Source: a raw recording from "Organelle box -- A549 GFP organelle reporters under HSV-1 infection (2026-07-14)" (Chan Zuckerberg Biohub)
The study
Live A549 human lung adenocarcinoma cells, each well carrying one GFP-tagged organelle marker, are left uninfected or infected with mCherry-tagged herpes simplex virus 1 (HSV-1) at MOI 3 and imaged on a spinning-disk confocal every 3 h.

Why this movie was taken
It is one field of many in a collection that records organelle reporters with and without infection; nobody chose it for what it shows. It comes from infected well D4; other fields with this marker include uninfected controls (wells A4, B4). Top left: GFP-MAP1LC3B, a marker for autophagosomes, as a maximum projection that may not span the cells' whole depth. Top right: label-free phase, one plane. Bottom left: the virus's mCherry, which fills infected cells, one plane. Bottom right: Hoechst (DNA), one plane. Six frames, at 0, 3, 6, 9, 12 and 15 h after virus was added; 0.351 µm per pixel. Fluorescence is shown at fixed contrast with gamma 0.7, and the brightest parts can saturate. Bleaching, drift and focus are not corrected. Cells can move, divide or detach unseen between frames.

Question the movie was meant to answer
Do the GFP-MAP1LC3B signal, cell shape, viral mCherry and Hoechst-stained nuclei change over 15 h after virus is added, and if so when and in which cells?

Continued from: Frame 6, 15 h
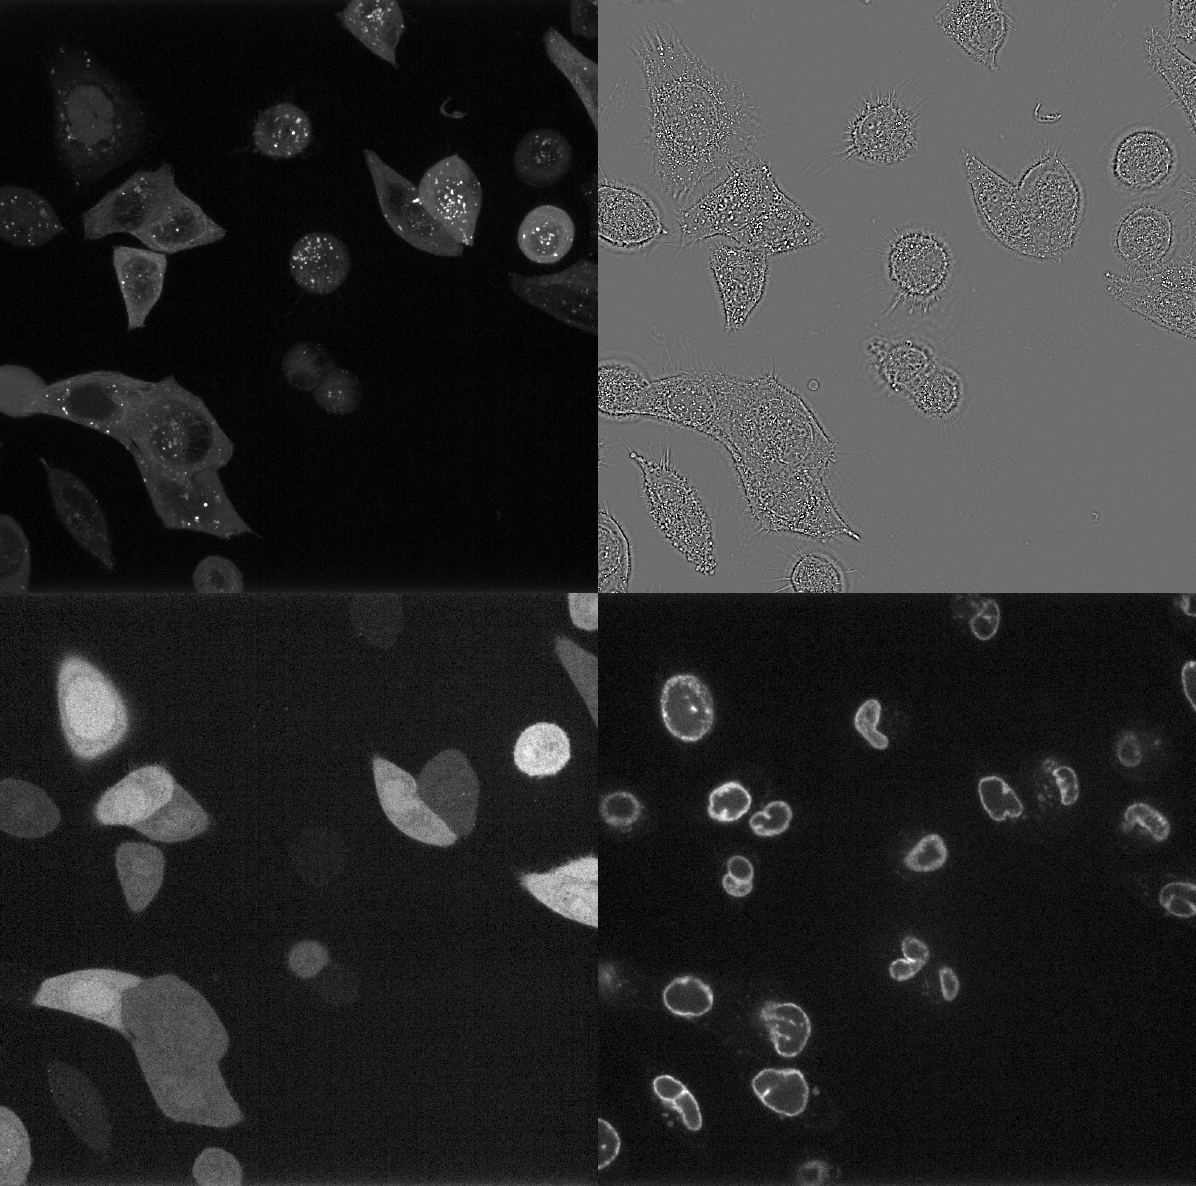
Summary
These A549 cells moved through an unsynchronised HSV-1 infection, each on its own schedule. At 0 h they were mostly spread, with filled nuclei, no mCherry and very different numbers of LC3B puncta. By 3 h many were drawing in their margins, before clear reporter signal. mCherry was evident in about a third of cells at 6 h, more than half by 9 h, and all but a few by 15 h. Wide variation in when single cells start HSV-1 expression is also known in fibroblasts (PMC6570482). Meanwhile, many nuclei changed from filled to rimmed, consistent with replication compartments displacing host chromatin (PMC5378911). Contraction and rounding were common by 9 h, but some cells respread, including positive ones.

LC3B puncta followed no single course, as expected if formation, clearance and viral restraint of autophagy are balanced differently in each cell. Several cells lost puncta as mCherry rose, though at different times; weakly positive cells kept bright ones. The strongest expresser had lost most cytoplasmic GFP by 15 h.

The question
Yes for mCherry, nuclei and shape; partly for LC3B. mCherry is absent at 0 h, at most a trace in one cell at 3 h, evident at 6 h, and then rises and spreads through 15 h. Hoechst nuclei show dark interiors by 6 h and rims in many cells by 9 h, with a late example in the central cell between 12 and 15 h. Cell cover falls from about 57% of the field at 0 h to 29% at 6 h and 22% at 15 h. Two other infected fields also contract, whereas three uninfected fields spread, divide and keep filled nuclei; the shape and chromatin changes are therefore associated with infection, although contraction begins before clear mCherry. LC3B changes are cell-specific: persistence at upper right, lasting loss in the lower diagonal cell, late loss at lower left, gain in the diagonal cell's neighbour, cytoplasmic loss at upper left. Bright puncta per nucleus rise between 3 and 9 h in the infected fields and fall in two of the three uninfected ones after 3 h, or throughout in the third, but thicker rounded cells could add to this. The upper-left GFP loss, over 80% in 15 h, exceeds the roughly 10 to 30% fall in average signal in uninfected cells, so bleaching alone is unlikely. The movie does not report autophagic flux.

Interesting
1. The bright GFP cell near the right edge, below a strongly mCherry-positive round cell, has displaced chromatin from 9 h yet no detectable mCherry through 15 h. It may be infected with delayed or absent reporter expression, or stressed. I am confident in the mismatch, unsure of the cause. Staining for ICP4, ICP8 and viral DNA would test it.

2. The cells richest in bright puncta late on (upper-right, central and this right-hand cell) are weak or negative for mCherry, and the lower-left cell loses its puncta by 15 h, after combining them with strong mCherry at 9 and 12 h. Autophagy might delay expression, or early infection might induce puncta that later viral proteins suppress. Confidence is low: there are few cells, and the lower diagonal cell's neighbour gains puncta while mCherry-positive. ATG5 knockout, bafilomycin and mutants lacking ICP34.5 or Us3, the latter reported as the main restraint in non-neuronal cells (PMC9655901), would help separate these.

3. The upper-left nucleus outshines its cytoplasm in GFP at 15 h because nuclear signal rises about threefold while cytoplasm dims. Entry with retention, or a changed nuclear barrier, is possible; loss from the cytoplasm alone is not enough. GFP-LC3B formed no nuclear puncta in infected oligodendroglial cells (PMC12294389), and the signal here is diffuse. The reversal is clear, its generality unknown. Z-stacks, photobleaching recovery and a free-GFP control would test this.

